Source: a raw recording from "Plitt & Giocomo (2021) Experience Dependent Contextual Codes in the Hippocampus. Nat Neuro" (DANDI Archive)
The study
Head-fixed mice run virtual linear tracks whose appearance can be blended between two extremes (morph 0 and morph 1) during two-photon imaging of hippocampal CA1. It asks how prior experience shapes how CA1 represents position and context.

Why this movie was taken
One of many sessions, not selected for its content; it may be uneventful. Awake male mouse R2 (CaMKII-cre), rare morph group, trained largely on the extremes. Excitatory neurons in the pyramidal layer express GCaMP6f, brighter as calcium rises with firing. Left: fluorescence. Right: same field, rise above each pixel's clip median divided by local noise; active cells are bright spots, fine speckle is noise. Clip 0 to 44.95 s, 140 frames, each averaging 5 raw frames (about 0.32 s), smoothed over neighbouring frames, binned and rigidly aligned, so fast events are blurred and steady activity is hidden on the right. No bleaching correction; scale not recorded. Lap 37 (morph 1) ends 1.0 s; lap 38 (morph 0) 2.8-14.7 s; lap 39 (morph 1) 25.5-36.4 s; lap 40 (morph 0) from 38.4 s. Rewards 30.1 and 43.2 s. Licking 5.4-11.3, 27.0-32.5, 40.0-45.0 s. Running nearly stops about 30-32 s and slows at the end; it continues between laps 38 and 39.

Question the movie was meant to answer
Which cells become active, when, and does activity relate to track position, morph, reward or running?

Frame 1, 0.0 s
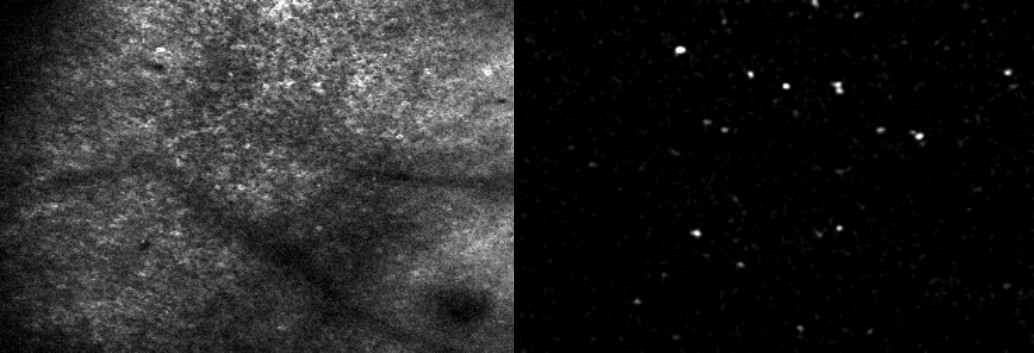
The pyramidal layer of dorsal CA1 is a dense sheet of excitatory neurons, and here they carry GCaMP6f. When a cell fires a burst, calcium enters through voltage-gated channels and the indicator brightens quickly, then fades over several hundred milliseconds, so each signal is a delayed, smeared report of spiking. The somata pack most visibly in the upper part of the field. The branching shadows across the tissue are probably blood vessels, which contain no indicator and absorb light.

In other work, many CA1 pyramidal cells act as place cells, firing in one part of a track and staying nearly silent elsewhere; when the context changes, some shift fields or fall silent (remapping). Alternating morph 1 and morph 0 laps test whether different ensembles are recruited, although reward, licking and running speed also vary.

At this moment the mouse is finishing lap 37 (morph 1), and activity is sparse: about ten compact, soma-sized spots stand clearly above their own baselines, scattered among many quiet neighbours, with two active spots touching. These cells could be coding the track's end or still carrying calcium from slightly earlier firing. One frame cannot separate position from morph or running; recurrence at the end of lap 39, also morph 1, would be a useful test.

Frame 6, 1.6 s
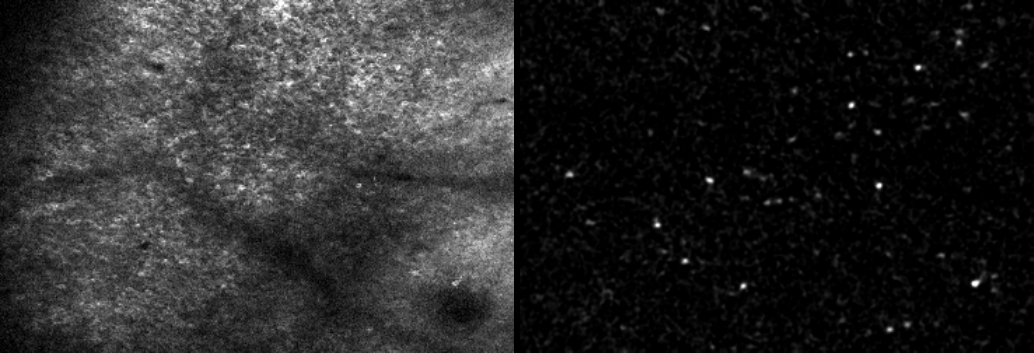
CA1 replaces almost its whole active ensemble as the mouse finishes lap 37 and enters the gap before lap 38, and the gap ensemble is larger than the one it replaces. The handover is staggered: the touching pair and several other cells have largely faded by 0.6 s, before the lap ends at 1.0 s, while the brightest cell stays high until about then and collapses by 1.3 s. Cells that were quiet at the start replace them. One brightens and dims again between about 1.0 and 1.6 s, and another, beside the round dark area, climbs to become one of the brightest. Cells clearly above baseline rise from about six at 1.0 s to about eighteen now, so several of the fainter spots are probably real, small responses among the speckle.

The fades probably reflect calcium clearance after firing stops, so the earlier spots were partly leftovers from slightly earlier spiking. Because the turnover starts before the lap boundary, the lap's end alone cannot explain it; successive place fields would fit. The newcomers may code the end zone or the gap, or fire independently of position. The gaps after later laps can test whether they return.

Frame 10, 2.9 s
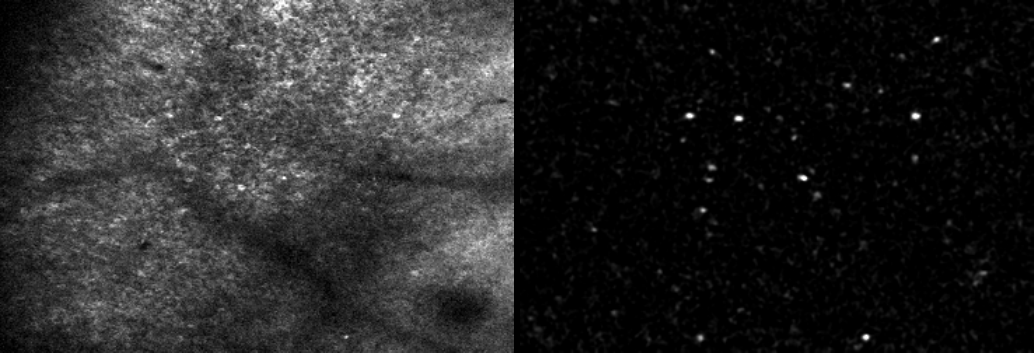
CA1 turns over its active ensemble again as the mouse leaves the gap and enters lap 38 (morph 0). The gap cells drop out at different times: the one beside the round dark area dims from 2.3 s and is essentially gone now. Another, already active at 1.6 s, climbs to a peak around 1.9-2.3 s and falls steeply by 2.9 s, a time course that fits a brief burst followed by calcium clearance.

Replacements arrive in steps. One cell near the lower edge rises from 2.3 s, at least two others are bright by 2.6 s, and two more appear strongly only at 2.9 s. The earliest rise precedes the 2.8 s lap start, so that cell probably began firing in the gap; temporal smoothing leaves the 2.6 s onsets ambiguous.

These cells may code the approach to the start, the new scene, or neither. Recurrence at lap 40 (morph 0) but not lap 39 (morph 1) would favour morph; recurrence at both would favour position.

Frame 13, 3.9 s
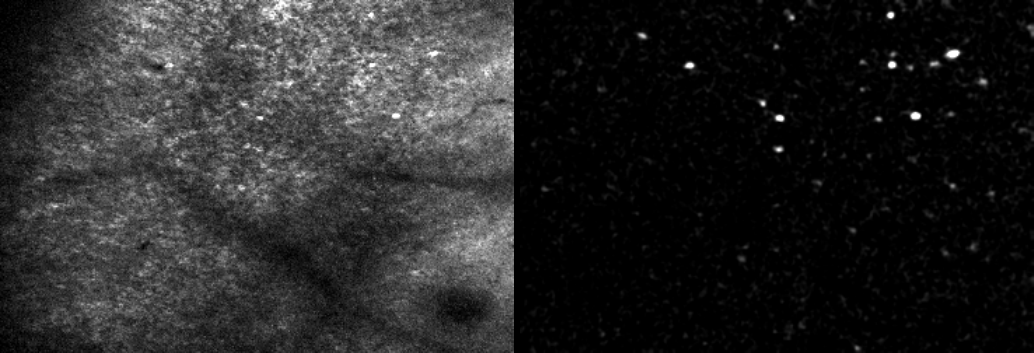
CA1 passes activity from the lap-start cells to a new set within the first second of lap 38 (morph 0). The cell near the lower edge and one of the upper cells are almost gone by 3.2 s. A neighbour of the latter lasts until 3.2 s, then fades. Recruitment is again staggered: one cell is bright by 3.2 s, several join by 3.6 s, and at least two more strengthen by 3.9 s.

One cell bridges the handover, brightening from 2.9 to 3.2 s and staying high through 3.9 s. That outlasts a typical GCaMP6f decay after one brief burst, so it probably kept firing, as a cell with a broader place field might.

Licking has not begun and no reward has come, so neither directly explains this sequence. Successive fields near the track start fit, but running and morph remain possible. The active cells now lie mostly where somata look densest, which may reflect sampling; in other work, neighbouring CA1 cells show little topographic order.

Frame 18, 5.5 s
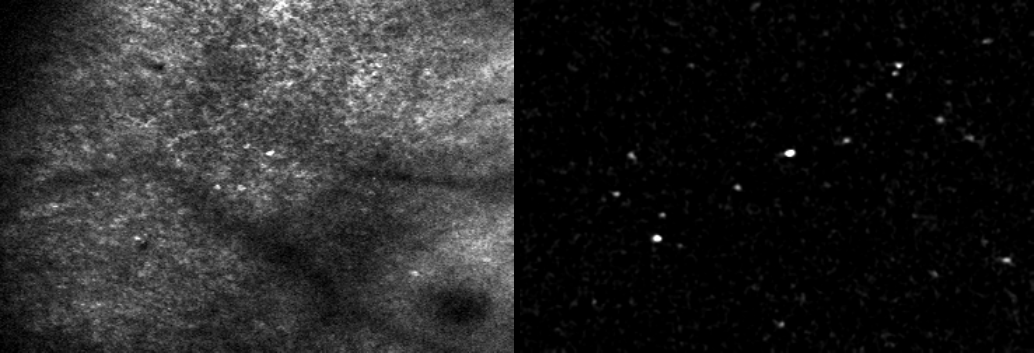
CA1 hands over its active ensemble again as the mouse moves deeper into lap 38 (morph 0), and strong activity thins from roughly eight cells to two. The early-lap cells drop out one by one: one of the brightest falls sharply by 4.2 s, while two neighbours fade together between 4.2 and 5.2 s. One cell in the upper layer stays bright until 4.9 s, so it probably kept firing before its calcium cleared.

Other cells briefly fill the interval. One at the field's edge peaks around 4.5 s, and one near the round dark area peaks around 4.9 s. The latter lies several cell widths from the cell beside the dark area that fired in the gap, and was silent then, so these are two cells with different preferred moments. Two more then dominate, one strong by 5.2 s and the other by 5.5 s.

Licking starts at 5.4 s, after the first of these rises, so it cannot have triggered that cell; anticipation remains possible. Both sit away from the early cluster, weakening any hint of regional recruitment. Successive place fields still fit.

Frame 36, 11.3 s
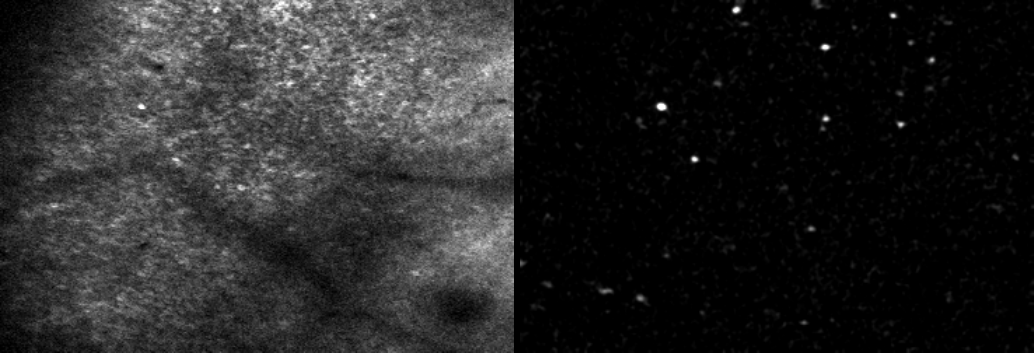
CA1 keeps passing activity through successive small groups as the mouse runs the middle of lap 38 (morph 0), even though licking continues and running slows from about 63 to 15 cm/s. The two cells dominant at 5.5 s still keep about half their signal at 6.5 s and are gone by 7.4 s, as expected if firing stopped and calcium cleared. Different cells are strong at 6.5, 7.4 and 8.4 s, and by 9.4 s at least four more are prominent.

Some responses last longer. A cell at the field's edge, beyond the round dark area, is detectable from 7.4 to 9.4 s and strongest near 8.4 s, so it probably fired repeatedly, perhaps across a broader field. Another is clear by 10.3 s and brighter still at 11.3 s, joined by several new cells.

No clearly active cell spans the whole lick bout, and no reward arrives, so neither a sustained lick signal nor reward delivery explains this turnover. Nor does slowing short of a stop empty the ensemble: about seven to fifteen cells stay active throughout. Successive place fields fit better, although sequences tied to elapsed time could look similar within one lap.

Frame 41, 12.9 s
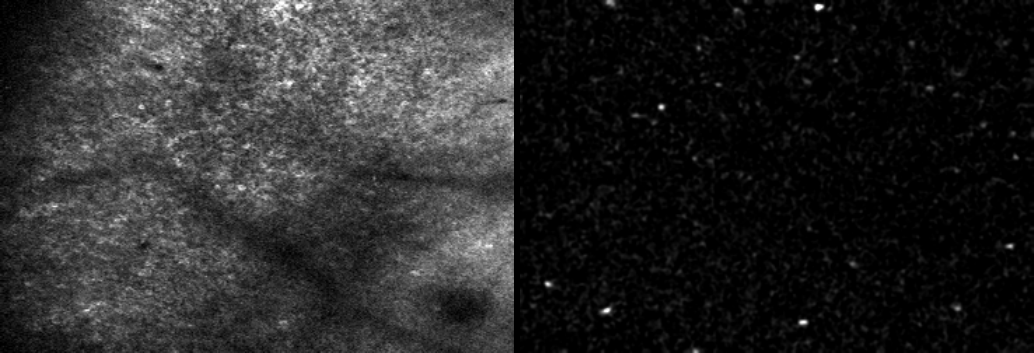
CA1 continues its relay through the later part of lap 38 (morph 0), and the handover spans the end of licking at 11.3 s. The group in the upper layer fades mostly by 12.0 s. The brightest cell stays strong until 12.3 s, then drops to a weak remnant by 12.9 s, so it probably kept firing across the end of the lick bout before its calcium cleared.

Two close neighbours show how local the switch can be: one fades by 11.6 s while the other rises, peaks near 12.0 s and is almost gone by 12.9 s. A cell near the vessel shadow rises sharply by 11.6 s and is gone by 12.9 s, whereas one near the lower edge lasts longer. Others strengthen only at 12.6-12.9 s.

These staggered onsets argue against one common response to stopping licking, though individual cells could respond to it. Successive place fields still fit. Recurrence late in lap 39 would favour position over morph.

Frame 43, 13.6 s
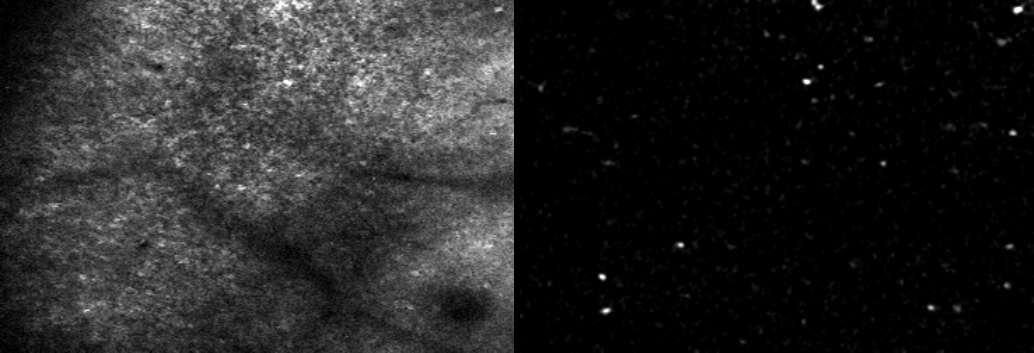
CA1 renews most of its active ensemble as the mouse nears the end of lap 38 (morph 0), with licking already over and no reward given. Two of the outgoing cells, one in the upper layer and one near the lower edge, lose nearly all their signal by 13.3 s, and a third fades more gradually by 13.6 s. Another two flare only around 13.3 s, as expected from brief bursts blurred by the indicator.

At least four replacements are faint at 13.3 s and bright at 13.6 s, including one at the far corner of the upper layer. One newcomer lies beside a cell that stays bright throughout, so close neighbours are again switching independently. That steady cell, and one at the upper edge, probably keep firing, perhaps across broader fields.

The newcomers may have fields near the track's end. This moment is about as far in time from the lap's end as the first frame was from lap 37's, but running speed may differ, so the late part of lap 39 remains the better test of position against morph.

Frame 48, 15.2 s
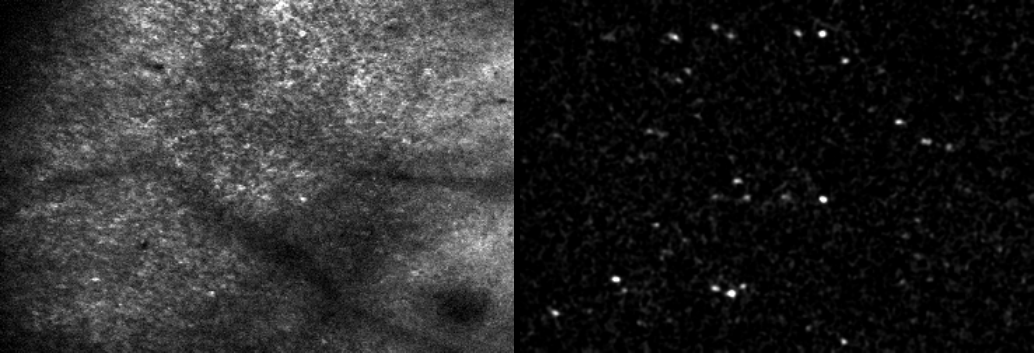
CA1 changes its active ensemble across the end of lap 38 (morph 0), and the handover is again staggered, starting before the boundary at 14.7 s. The steady cell and the corner newcomer noted at 13.6 s fade almost completely by 14.2 s. A brief responder peaks about then and is gone by 14.9 s. Several upper-layer cells emerge from 14.2 s and are strong by 14.6 s; one stays bright through 15.2 s, probably through continued firing.

Two close neighbours near the lower edge trade activity between 14.2 and 14.9 s. Another cell there strengthens from 14.6 s, with two adjacent cells following by 15.2 s. The finest flecks now are noisier, so they should not be counted as recruitment.

Half a second into this gap, the ensemble does not resemble the one seen at the same delay after lap 37 (morph 1): the cell beside the round dark area is silent, and the overall pattern of active cells is essentially unrelated. What CA1 carries into the first moments of a gap may therefore depend on the track just left, though speed and trial variability remain possible explanations.

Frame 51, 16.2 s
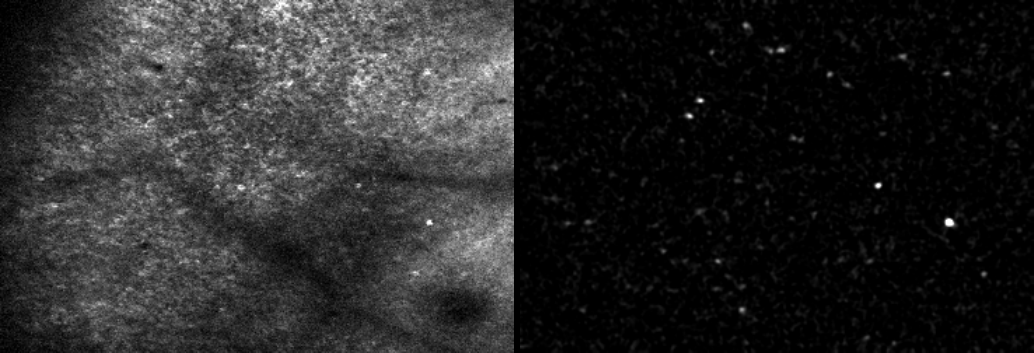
CA1 replaces its lap-end cells with a smaller group as the mouse keeps running in the gap after lap 38, and this group includes cells that fired in the gap after lap 37. The brightest upper-layer cell has nearly lost its signal by 15.5 s, so its firing probably stopped around the lap boundary. The adjacent lower-edge cells stay bright together until 15.5 s and then fade by 16.2 s, consistent with a shared brief period of firing.

Two newcomers become strong by 15.8 s and remain so at 16.2 s. The brighter, in the tissue near the round dark area, was only faint at 15.5 s, so it probably burst strongly or repeatedly. Two close upper-layer neighbours follow, one visible from 15.8 s and the other clear only at 16.2 s.

All four were also active at 1.9-2.6 s, at nearly the same delay of about one to two seconds after lap 37 ended. Here the preceding lap was morph 0 and there morph 1, so these cells follow something the two gaps share, such as time or distance since the track ended, or the gap's own scene, rather than morph. Running has not stopped, although it is slowing from about 56 to 28 cm/s.

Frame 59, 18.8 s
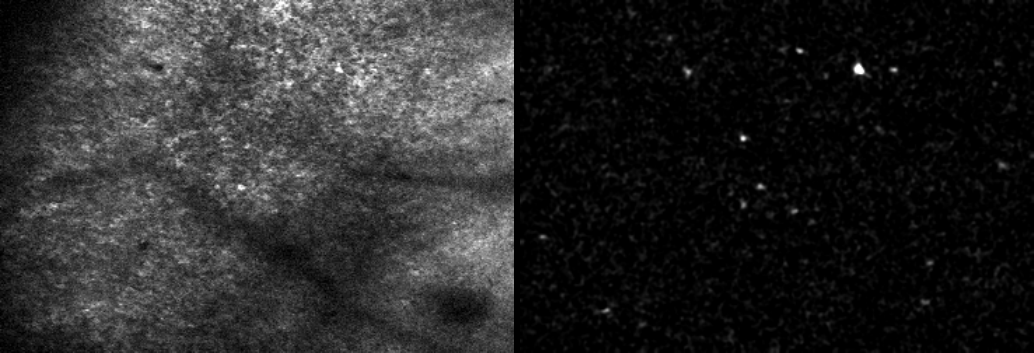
CA1 keeps relaying activity from cell to cell well into the gap after lap 38, with the mouse still running and neither licking nor reward. The strong cell near the round dark area holds until 16.5 s and is only a remnant by 17.1 s. The paired upper-layer neighbours separate in time: one fades by 17.1 s while the other stays bright, then nearly disappears by 17.5 s.

The cell right beside the dark area, which fired within a second of lap 37's end, now returns, but later: it peaks at 17.5 s, almost three seconds after lap 38 ended. Gap firing can therefore recur without fixed timing.

Two other upper-layer cells are bright by 17.1 s and a third by 17.5 s. The third is nearly gone by 18.4 s, whereas one of the first two stays clear until then, probably through continued firing. Another upper-layer cell rises by 18.4 s and dominates at 18.8 s.

This turnover off the track means advancing through a lap is not required for sequential activity. In other work, hippocampal cells on a treadmill can follow elapsed time or distance run (PMC10712950); either is possible here, but for cells seen in only one gap, unrelated bursts could look similar.

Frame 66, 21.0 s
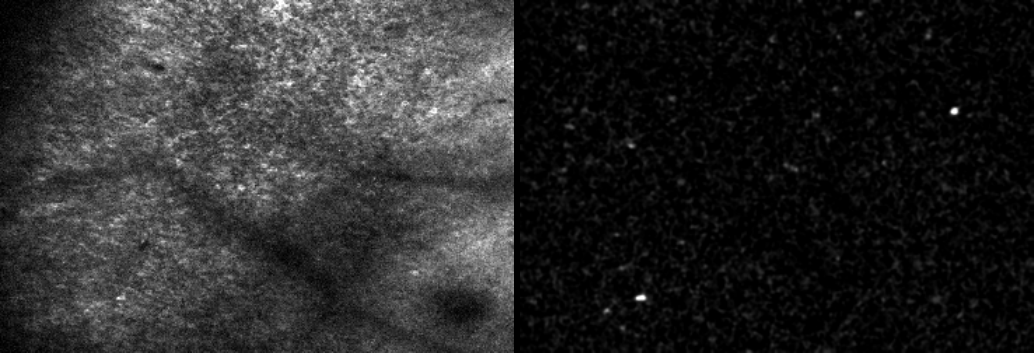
CA1 keeps its activity sparse and moving between cells more than six seconds into the gap after lap 38, with the mouse still running and neither licking nor reward. The upper-layer cell that dominated at 18.8 s stays strong until 20.0 s, fades by 20.4 s and is gone by 20.7 s, so it probably kept firing for over a second before its calcium cleared.

Two local handovers stand out. Toward the field's edge, one cell is bright from 19.4 to 20.0 s, then dims as a close neighbour rises by 20.4 s and stays high. Near the lower edge, a cell peaks around 19.1-19.4 s and declines slowly, still at about half its peak at 20.7 s, when another in the same area emerges; that one is strong now. Elsewhere, a cell peaks around 20.0-20.4 s and is gone by 21.0 s.

Only two cells remain strong, far apart, so recruitment is much sparser than at the lap's end. The mouse is running at about 63 cm/s, faster than late in lap 38, so slowing cannot explain this; weaker spatial drive in the gap fits better.

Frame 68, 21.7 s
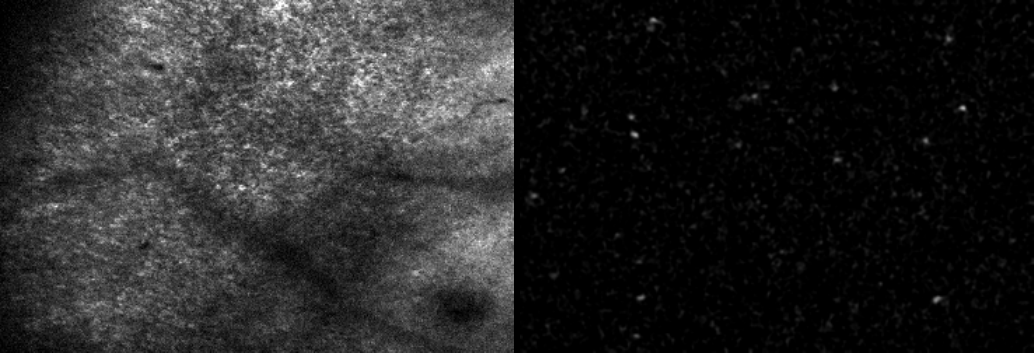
CA1 falls to its quietest state so far, as both cells that were strong at 21.0 s stop and no equally strong cell replaces them. They drop out separately: the one toward the field's edge collapses to a faint trace by 21.3 s, while the lower-edge cell stays bright until then and is only a weak remnant by 21.7 s. Calcium clearance after firing stops fits both declines, and the staggered timing argues against a whole-field focus shift.

The new activity is weak. A cell beside the round dark area emerges at 21.3 s and persists, two close upper-layer neighbours are clearest at 21.7 s, and a modest signal appears right next to the collapsed edge cell, probably from an adjacent cell. These may be small bursts or the start of larger ones.

Lap 39 is almost four seconds away, with no licking or reward, and the mouse is running at about 60 cm/s, as fast as in busy parts of lap 38. Fast running alone therefore does not recruit many cells; the lull fits weak spatial drive in the gap.

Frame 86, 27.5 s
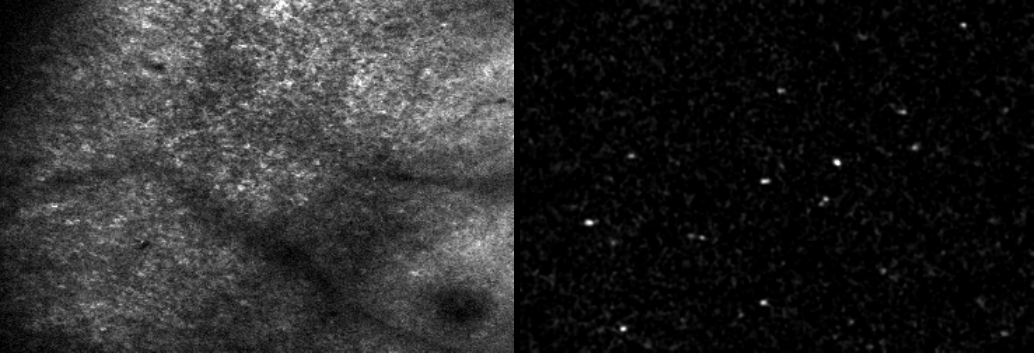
CA1 recovers from its lull only briefly, falls quiet again, then recruits a much larger ensemble as lap 39 (morph 1) begins, and it is not the ensemble that opened lap 38 (morph 0). At 22.6 s three well-separated cells are strong. One is the upper of the weak upper-layer pair from 21.7 s, so that signal was the start of a larger burst. A cell toward the field's edge stays bright through 24.3 s, probably by continued firing, while two others join it. By 24.6 s only a rising central cell and a fading one stand out.

About fifteen cells are active at 25.5 s and over twenty at 25.9 s, including two touching neighbours. Some are already bright at the lap boundary, so they may have begun firing just before it, though smoothing blurs the onset. Most give way by 26.5 s and again by 27.5 s; three that rise before licking starts at 27.0 s stay bright across it.

Running holds near 60 cm/s throughout, so track entry rather than speed drives this recruitment. The cells that marked lap 38's first metre are almost all silent at the same positions here. Remapping between morphs explains this well, as CA1 does between distinct environments in other work (PMC4749549), but a second lap of each morph is needed to exclude lap-to-lap instability.

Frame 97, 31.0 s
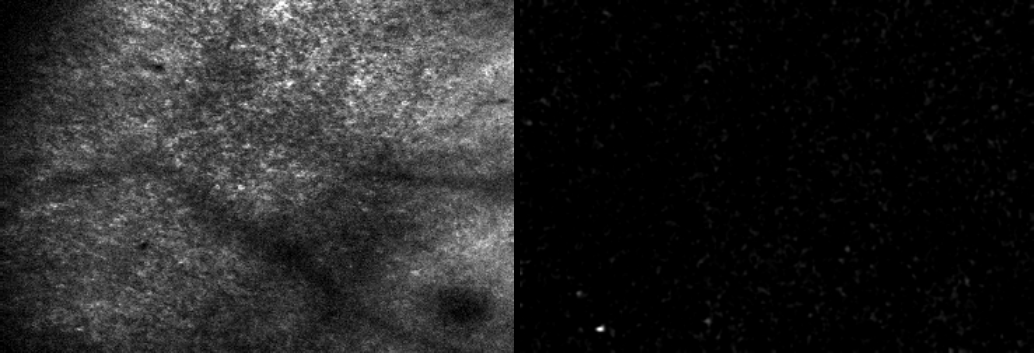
CA1 keeps its lap 39 (morph 1) relay going until about 29 s, then falls almost silent as the mouse nearly stops and collects reward. At 28.1 s a new group dominates, including two close upper-layer neighbours that stay bright through 29.1 s, probably by continued firing. One is gone and the other weak by 29.8 s. Active cells fall from about twenty at 29.1 s to nine at 30.1 s, so thinning begins before the reward, and by 31.0 s one strong cell remains.

That cell, near the lower edge, builds from about 28.5 s, is bright at 29.8 s and peaks around 30.4 s. It began firing before reward, fitting approach, slowing or a place field here better than delivery. Two other cells flare only between 29.8 and 30.4 s, too close to delivery for smoothed frames to order, and one active at 27.5 s re-brightens at 30.4 s, then fades.

Licking continues, so it cannot sustain the ensemble. Lost running-related drive, with position no longer advancing, probably explains the silence; lap 38 stayed active at 15 cm/s, so a near-stop matters more than slowing. The background also dims, but it was similarly dim at 0.0-1.0 s with several cells visible, so dimming alone does not hide firing.

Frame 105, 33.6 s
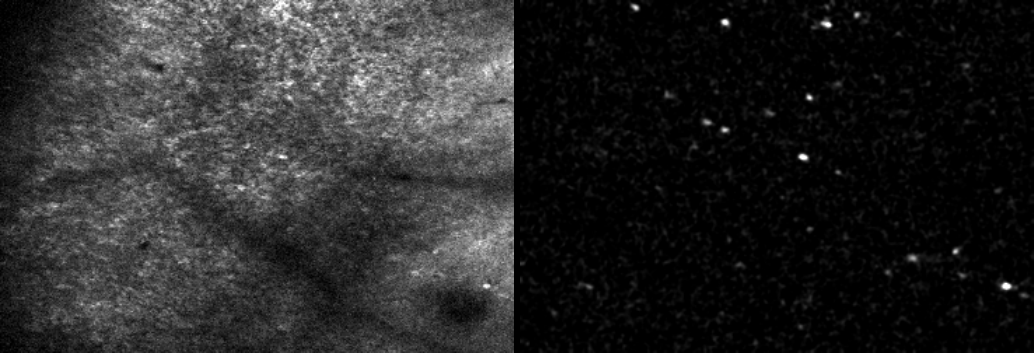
CA1 leaves its near-silent state and restarts its relay as the mouse resumes running after the reward stop, with the rest of the lap 39 (morph 1) track still ahead. Through 32.3 s the field stays almost empty despite continued licking. The persistent lower-edge cell fades by 31.4 s, returns weakly at 32.0 s and then declines gradually, still faintly visible at 32.7 s, so it probably fired a small second burst during the pause.

Recruitment then builds in steps. One cell above the round dark area is faint at 32.3 s, strong from 32.7 to 33.3 s and already fading at 33.6 s, while another beside the dark area rises to replace it. An upper-layer cell flares at 33.3 s, and by 33.6 s about ten cells are active.

Recovery close to running onset supports locomotion-related drive as the missing input, with renewed movement through place fields probably adding to it. Licking ends at 32.5 s, however, so the two cannot be fully separated. Background flicker returns too, consistent with recovering neuropil activity, though motion could contribute.

